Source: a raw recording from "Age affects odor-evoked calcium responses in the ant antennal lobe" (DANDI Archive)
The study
The authors image odour-evoked calcium signals in the antennal lobe of living clonal raider ants (Ooceraea biroi), about two weeks old (nurse-like) or two months old (forager-like), to ask whether odour coding differs with age. Stimuli are five general odorants, two alarm pheromones or paraffin oil solvent.

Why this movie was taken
It is one of many recordings in that comparison, not chosen for what it shows. A 61-day-old worker receives 48% isopropanol, a general odorant, triggered from 2.4 to 7.4 s. GCaMP6s in Orco-positive olfactory sensory axons reports calcium in the glomeruli (two-photon). Right antennal lobe; up is lateral, right is anterior. Top row: mean of 4 planes 25-70 µm deep; bottom row: 4 planes 85-130 µm deep. Left: fluorescence, contrast set separately per row. Right: dF/F against the first 3 volumes (dark grey no change, brighter a rise, black a fall). 40 volumes, 1.21 s apart, 0 to 47.18 s; 0.385 µm per pixel. Only 8 of 33 planes are used, so some glomeruli are missed. Planes are aligned in x and y only; depth motion can cause flicker or lobe-wide bright and dark mottling, and bleaching slow dimming.

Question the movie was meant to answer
Does fluorescence in the antennal lobe change around the isopropanol stimulus, and if so where, when and for how long?

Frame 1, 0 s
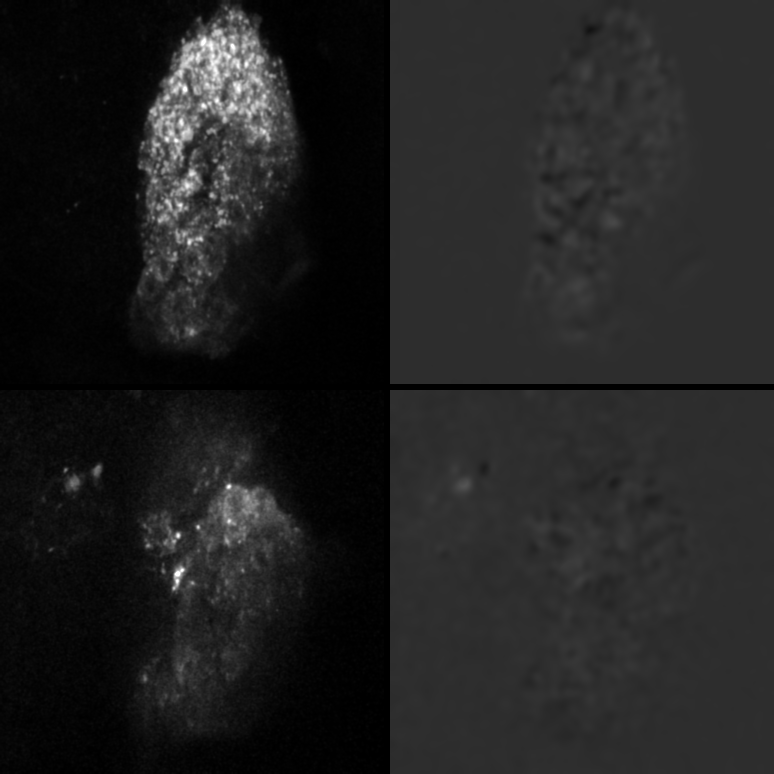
The antennal lobe is the ant's first olfactory relay. Sensory neurons in the antenna use odorant receptors paired with the co-receptor Orco, and odour binding depolarises them and sends spikes down their axons. In clonal raider ants, other work finds roughly 500 glomeruli, in which axons thought to share a receptor type converge onto projection neurons and local interneurons. Here GCaMP6s sits only in the Orco-positive axons, so the signal reports presynaptic calcium in the sensory input, not the lobe's output. Isopropanol, arriving at 2.4 s, will test which of these inputs carry its receptors and how long they stay active.

For now the axons are at rest. Their terminals fill the shallow lobe as dense puncta, brightest laterally, around a darker core that probably holds few labelled endings. In the deeper planes, labelled neuropil is strongest at the lateral-anterior part, with small bright patches along and beyond the posterior edge. This resting brightness reflects indicator amount and terminal density as well as calcium, so it does not identify active glomeruli. The dF/F is nearly flat, as expected for a volume within its own baseline; the adjacent light and dark spots at the posterior patches suggest slight tissue movement rather than firing.

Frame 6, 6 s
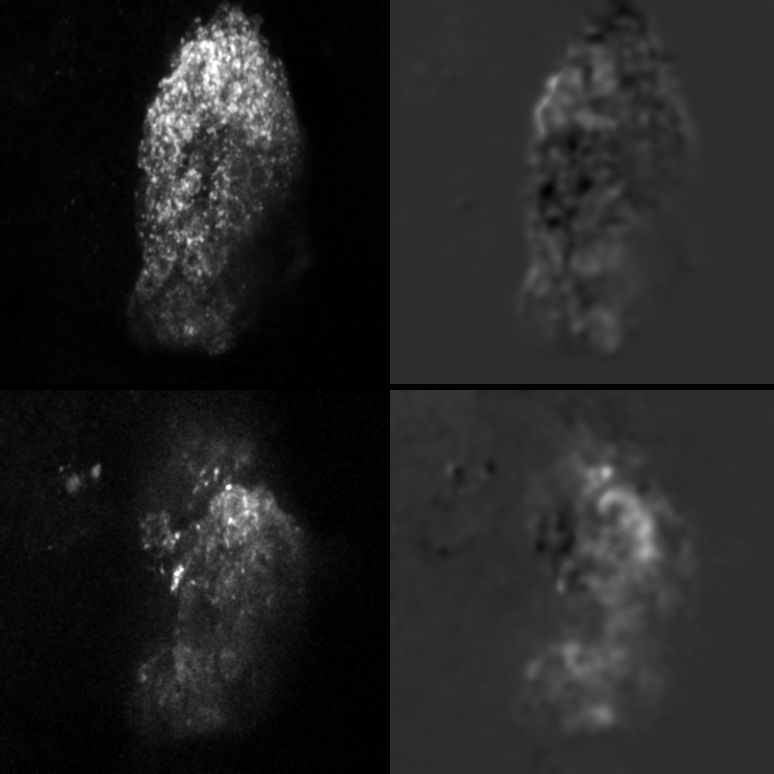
Isopropanol has probably begun to drive a subset of the sensory axons, with calcium rising most clearly in the deeper lobe. Little changes until about 3.6 s, when the deep medial part brightens faintly. By 4.8 s a lateral patch and the medial neuropil have risen, and by 6 s a curved band fills the lateral-anterior part. The lag after the trigger probably combines odour delivery, calcium build-up and slow GCaMP6s kinetics. Such a regional rise would fit activation of only those axons whose receptors detect isopropanol, but the band is too broad to assign to single glomeruli.

The tissue also seems to move. From 4.8 s the shallow lobe shows bright rims, a darkened lateral tip and dark mottling, while the deep posterior patches darken, so shallow firing or inhibition cannot be read here. The lateral deep patch could likewise be puncta shifting into the plane. The band is more convincing: it strengthens sharply from 4.8 to 6 s while the shallow mottling changes much less.

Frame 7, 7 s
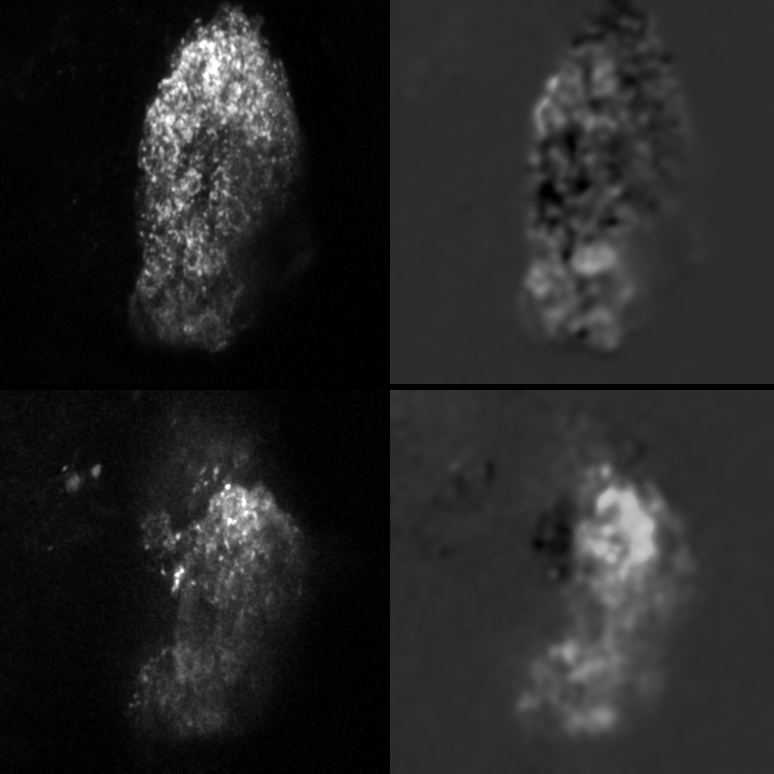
The isopropanol response is still building as the odour pulse nears its end. In the deep lateral-anterior neuropil, presynaptic calcium climbs steeply: the curved band thickens into a strong, continuous patch around a less active pocket, and smaller foci appear on its posterior side. Sustained spiking is probably bringing calcium into these terminals faster than they clear it, with slow GCaMP6s adding to the ramp. The size of the patch suggests several neighbouring glomeruli, though averaging four planes could merge them.

Medial inputs join at a similar pace. They look fainter mainly because their resting signal is dim: as a fraction of rest, the deep medial neuropil has risen about 50% against about 65% for the lateral-anterior region. In the shallow lobe, a compact, oval, glomerulus-like patch and a more posterior one rise by about 70-85%. This revises my view that no shallow firing could be read: these medial patches are probably responses, whereas the mottling and lateral darkening change little and remain ambiguous. The small deep patch lateral to the band fades as the band surges, consistent with shifting puncta.

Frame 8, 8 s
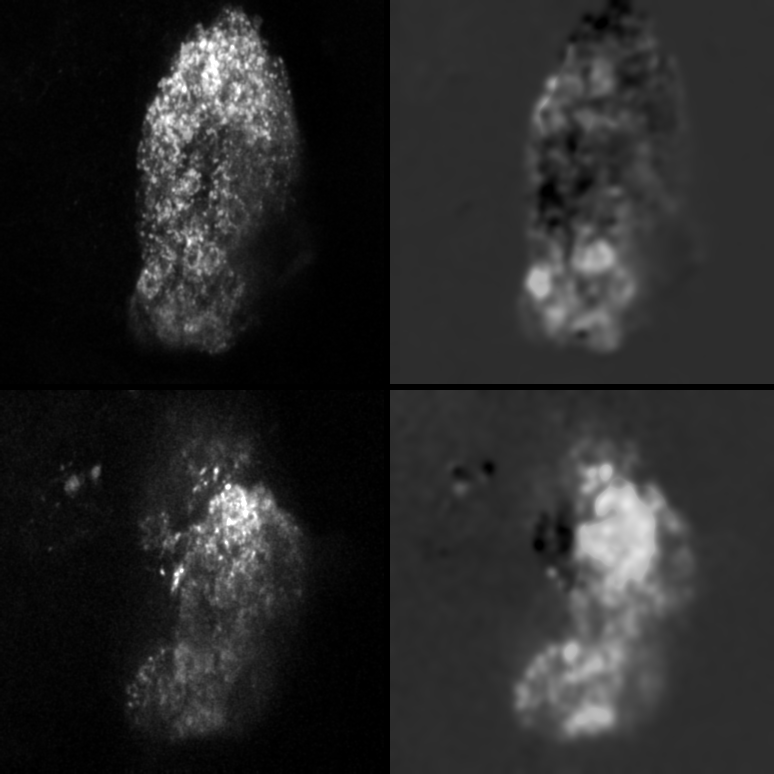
The sensory axons' calcium is still rising about a second after the odour trigger ended. Isopropanol probably lingers at the antenna and keeps the neurons firing, while slow GCaMP6s adds delay, so this overshoot does not by itself show persistent spiking. The deep lateral-anterior input rises from about 65% to 110% above rest, and the pocket inside the curved band joins it, making one nearly continuous active region. The pocket was not unresponsive but both later and weaker: it lags the band by about one volume and has only about a third of its fractional rise, perhaps because its axons carry less sensitive receptors.

Medial inputs strengthen just as fast. In the shallow lobe, the posterior-medial patch doubles its rise and sharpens into a compact spot, and the oval patch brightens; both match rings of puncta in the raw fluorescence. These look like single glomeruli whose terminals concentrate around the rim, strengthening the case for real shallow responses. Deep medial patches rise too. Paired light and dark spots at the posterior puncta, and the dark lateral tip, still suggest movement rather than inhibition.

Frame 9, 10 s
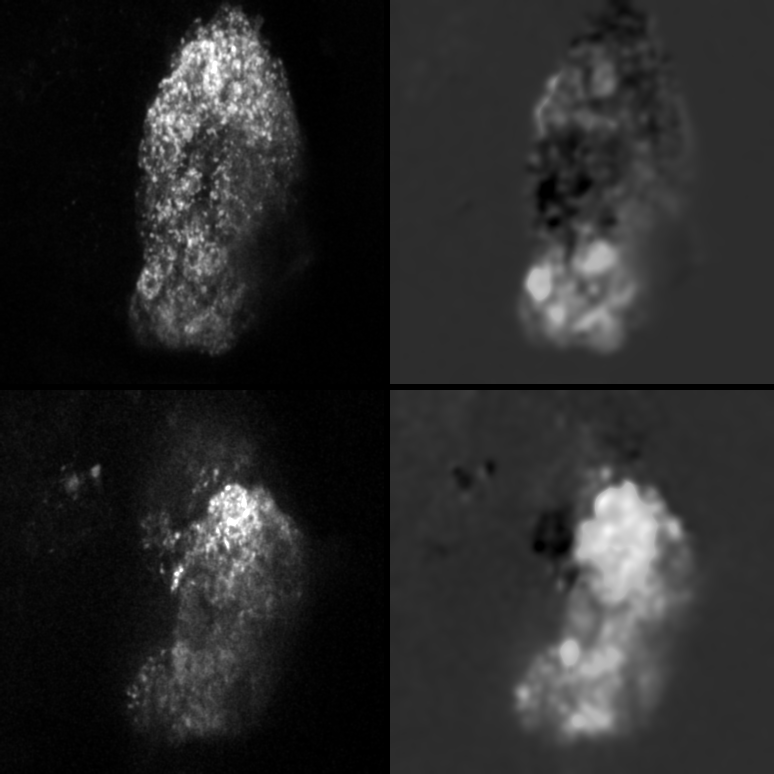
The sensory axons are still gaining calcium more than two seconds after the odour trigger ended, but the main deep response is slowing towards a peak. The lateral-anterior region climbs from about 110% to 130% above rest, a smaller step than the one before, while filling its remaining posterior notch and reaching slightly further along its anterior and medial edges. Calcium entry is probably coming into balance with clearance in the strongest terminals while weaker neighbours catch up. Lingering isopropanol and slow GCaMP6s decay could both sustain the signal, so continued spiking is not proven.

Medial inputs rise individually: the two compact shallow patches brighten further, and the posterior one, now more than 200% above rest, shows its ring of terminals more clearly in the raw fluorescence. A round deep medial focus also strengthens. Their stable positions favour glomerular responses over movement. By contrast, small spots just lateral to the main deep region fade together with their raw puncta as tissue beyond darkens, a change more like a depth shift than the end of firing.

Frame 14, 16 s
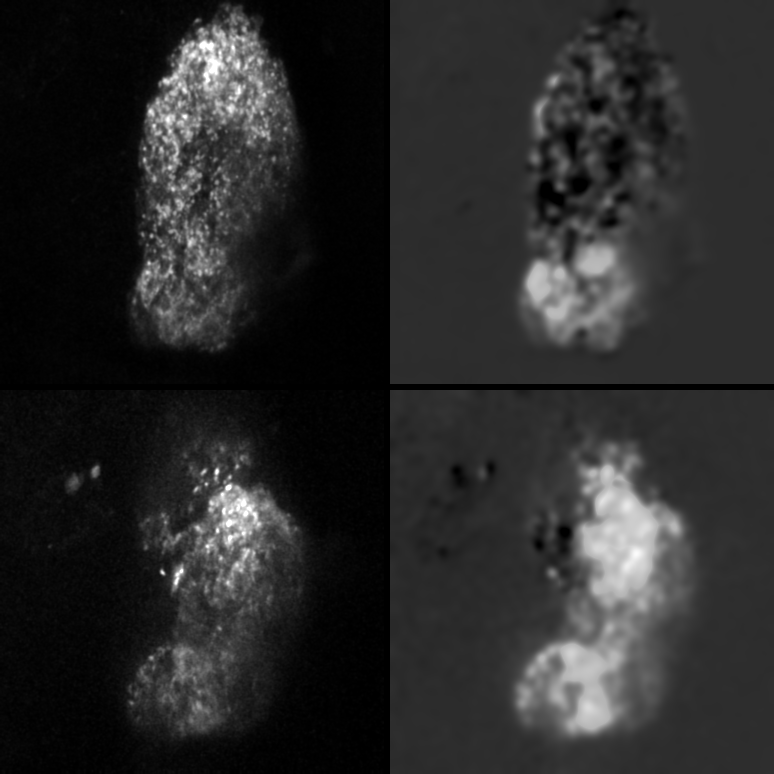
The strongest inputs have passed through their peak and may just be starting down, about eight seconds after the odour trigger ended. The deep lateral-anterior terminals hold about 130-135% above rest from 10 to 13 s, then slip to nearly 120% by 16 s. GCaMP6s decay alone would probably have produced a clearer fall by now, so lingering isopropanol or continued axon firing after the pulse is likely, though the movie cannot separate them.

The compact shallow medial glomeruli remain near their own peak. The posterior one loses its crisp ring of terminals and merges with neighbouring signal but keeps nearly all its brightness, so a change of depth explains its altered outline better than recovery. In the deep medial lobe, calcium keeps climbing until about 13 s, two to three seconds after the lateral-anterior input levelled off, and separate foci join into a broad active area that later surrounds a weaker pocket. Late recruitment is possible, but puncta emerge there at the same time. Lateral to the main deep region, the spots that faded earlier return with their raw puncta, supporting tissue drift rather than new odour input.

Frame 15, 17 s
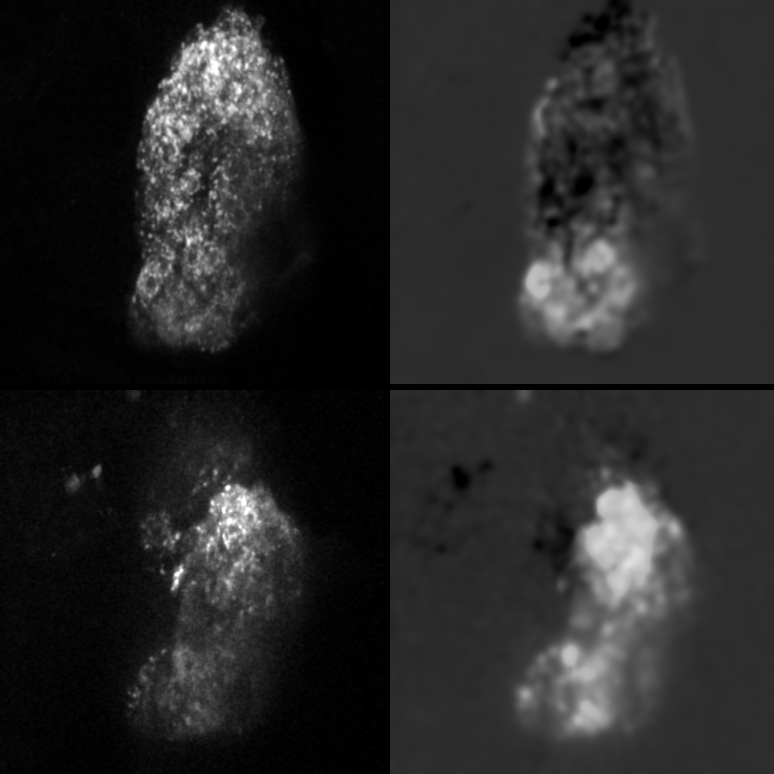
The lobe has probably shifted back in depth over this single volume, while the strongest isopropanol inputs stay active about ten seconds after the trigger ended. The deep lateral-anterior terminals keep high calcium across a compact core, but the region's edges retract and its signal slips to about 105% above rest, roughly a fifth below its peak. That drop continues the one begun by 16 s, so recovery may be starting, although the shift itself could account for part of it.

The broad deep medial area breaks into separate foci within 1.2 s. Recovering axons could contribute, but so abrupt a loss would be fast for GCaMP6s, and the puncta lateral to the main region vanish from raw fluorescence at the same time. In the shallow lobe, the posterior-medial glomerulus regains its crisp ring of terminals and its compact bright signal, while its oval neighbour shrinks slightly.

This corrects the 16 s note: the broad deep medial spread was probably largely a depth change, which weakens the case for late recruitment there. The shallow lateral darkening also deepens, again more likely movement than inhibition.

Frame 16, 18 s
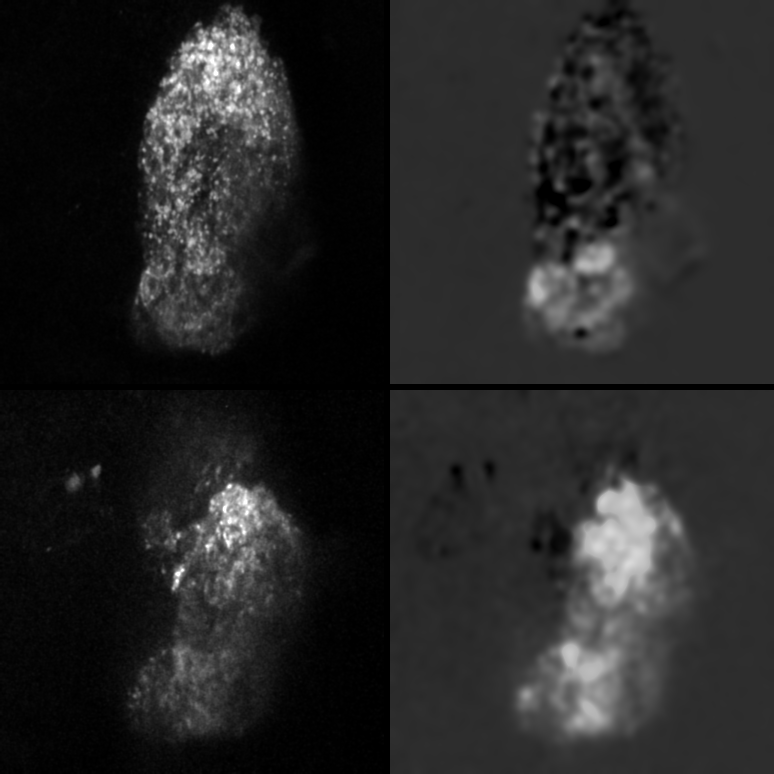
The strongest isopropanol inputs are still active about eleven seconds after the odour trigger ended, but they are weakening while the tissue has probably shifted in depth again. The deep lateral-anterior terminals keep nearly the same outline, so the response is not an artefact of one tissue position; their calcium signal, however, falls to about 95% above rest, some 30% below its peak. A steady loss across volumes at different positions is what tapering input would give, though the shift makes this one step uncertain.

In the shallow medial lobe, the posterior glomerulus shrinks to a crescent along its posterior edge as its ring of terminals blurs in raw fluorescence. Falling calcium should dim a glomerulus whose axons share a receptor fairly evenly, so this lopsided loss within 1.2 s fits part of it leaving the imaged planes. The oval neighbour stays bright. The fainter neuropil around both dims too; early recovery of weaker inputs is possible, but one volume cannot show it.

Deep medial foci partly rejoin, so their separation at 17 s was not lasting recovery. The shallow mottling rearranges and the bright posterior-lateral rim disappears, again favouring movement over firing or inhibition.

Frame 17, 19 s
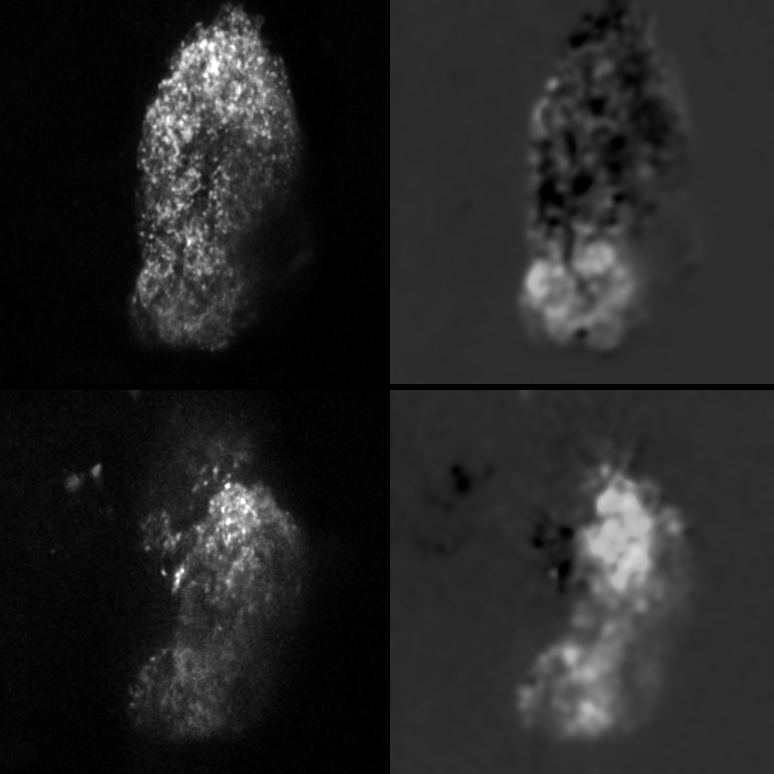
The strongest isopropanol inputs remain active about twelve seconds after the odour trigger ended, but recovery is probably under way. The deep lateral-anterior terminals drop to somewhat under 80% above rest, little more than half their peak, as the region's margins draw in and faint clefts appear inside. The puncta just lateral to this region reappear in raw fluorescence at the same time, so another depth shift probably exaggerates this step. Yet the signal has fallen in every volume since 16 s, and the shallow lobe lies in much the same position as at 17 s, when the deep signal was about 105%. Weaker axons between the strongest terminals may be recovering first, opening the clefts.

In the shallow medial lobe, the posterior glomerulus fills out again from its crescent, its oval neighbour stays bright, and the neuropil around both rises. This return supports the 18 s reading that part of the glomerulus had left the imaged planes, and weakens early recovery of the fainter shallow inputs.

The brightest deep medial foci fade into more diffuse signal. With the tissue moving, that probably reflects different terminals being sampled more than lasting loss of input.

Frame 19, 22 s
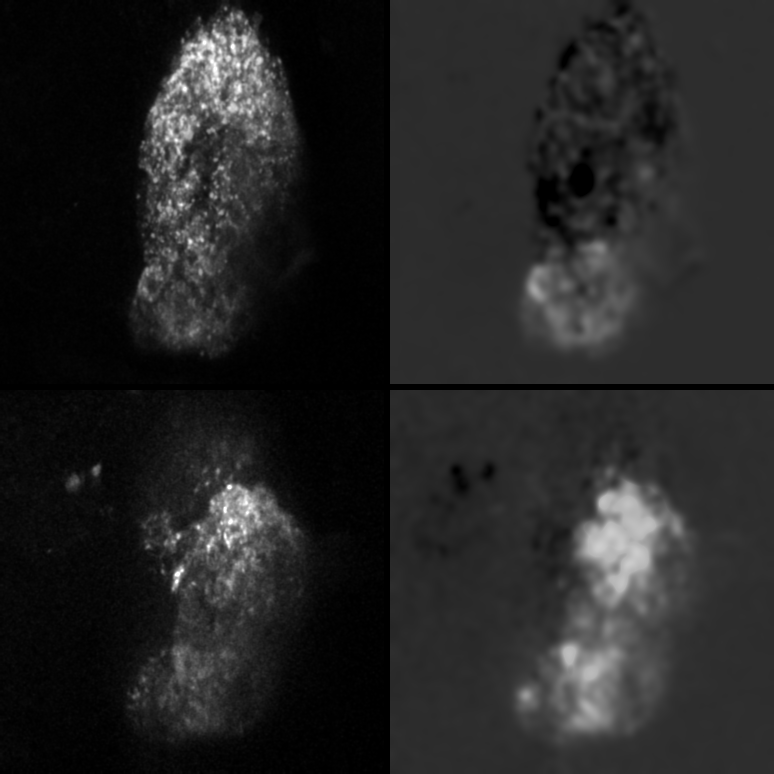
Both deep and shallow inputs have now partly recovered, more than fourteen seconds after the odour trigger ended. The deep lateral-anterior terminals stand near 80-85% above rest, about 60% of their peak. The clefts seen at 19 s largely close at 21 s and partly reopen as the signal briefly rises again, so depth motion rides on the slower decline.

In the shallow medial lobe, signal falls to about half its peak: the oval glomerulus loses much of its signal by 21 s and the surrounding neuropil dims further by 22 s. The posterior glomerulus fades to a rim that is brightest posteriorly, yet its ring of terminals remains visible in raw fluorescence, unlike at 18 s, so falling calcium is more plausible this time. Bleaching alone is unlikely, because the darkening of the lateral tip eases meanwhile. Tilt or depth motion could still produce opposite changes at the two ends, and the mottling rearranges between volumes.

Deep medial foci also persist, with a small posterior one now standing apart.

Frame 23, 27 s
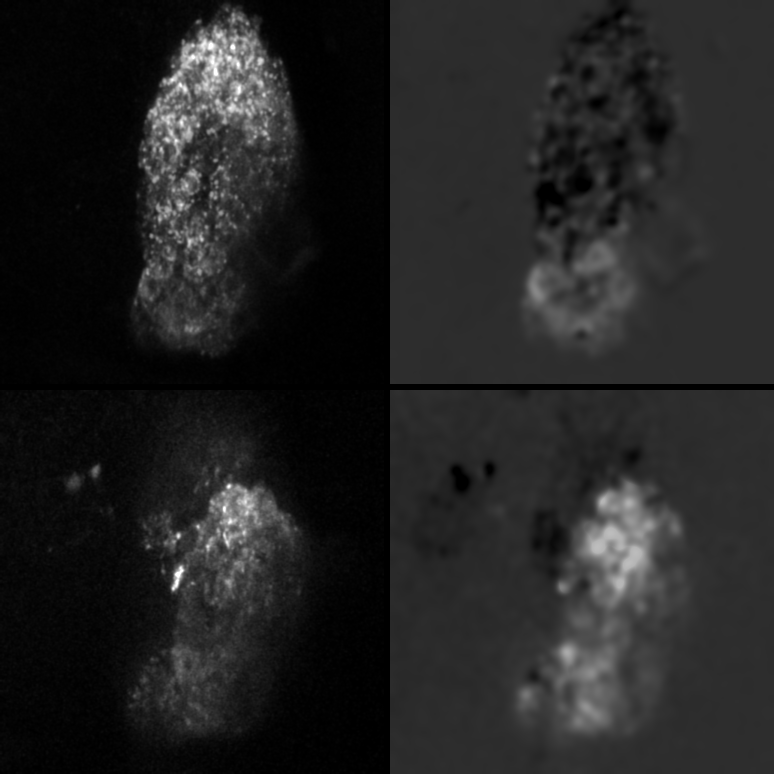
The deep lateral-anterior axons continue a smooth recovery, passing half their peak about 17 s after the odour trigger ended. Their presynaptic calcium falls from about 80% to 50% above rest between 22 and 27 s. The nearly continuous region loosens into rounded, roughly glomerulus-sized foci by 24 s, and by 27 s even its core is dimmer and crossed by wider clefts, as weaker terminals between the strongest ones drop back. Volumes at closely similar tissue positions, 17 with 24 s and 23 with 27 s, both show the drop, so true recovery is more likely than another depth shift. It is slower than GCaMP6s decay alone would probably be, suggesting that firing tapers as isopropanol clears. The foci that outlast their neighbours may be more sensitive or more strongly driven inputs.

Deep medial inputs dim over the same period by a similar fraction. In the shallow lobe, the oval glomerulus brightens again at 23 s and is still visible at 27 s, so its loss at 21-22 s was probably largely movement; overall, the shallow medial response is fading. The new spot beside the bright posterior-edge structure probably reflects movement.

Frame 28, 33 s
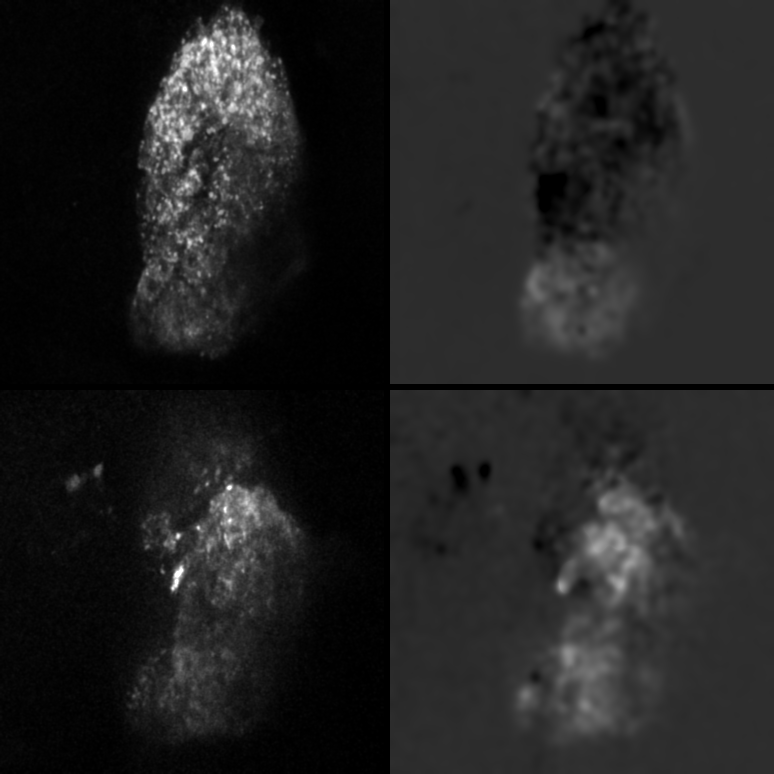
The sensory axons keep recovering, gradually rather than all at once, and some presynaptic calcium remains about 25 s after the odour trigger ended. The deep lateral-anterior foci dim while largely keeping their arrangement, so the same inputs seem to be winding down without new ones joining. Volumes at similar tissue positions, 27 with 31 s and 28-29 with 33 s, both show the loss, and the shallow lateral darkening does not deepen in step, so neither depth motion nor bleaching explains it well. A tail this long probably reflects isopropanol clearing slowly or lingering axon firing, more than GCaMP6s decay.

Deep medial inputs fade from distinct foci towards a diffuse glow. In the shallow lobe, the posterior glomerulus weakens but keeps a faint rim, while the oval one is still visible at 31 s and blends into its surroundings by 33 s; that last abrupt step may be partly movement. The spot beside the bright posterior-edge structure lengthens into a streak, probably also displacement.

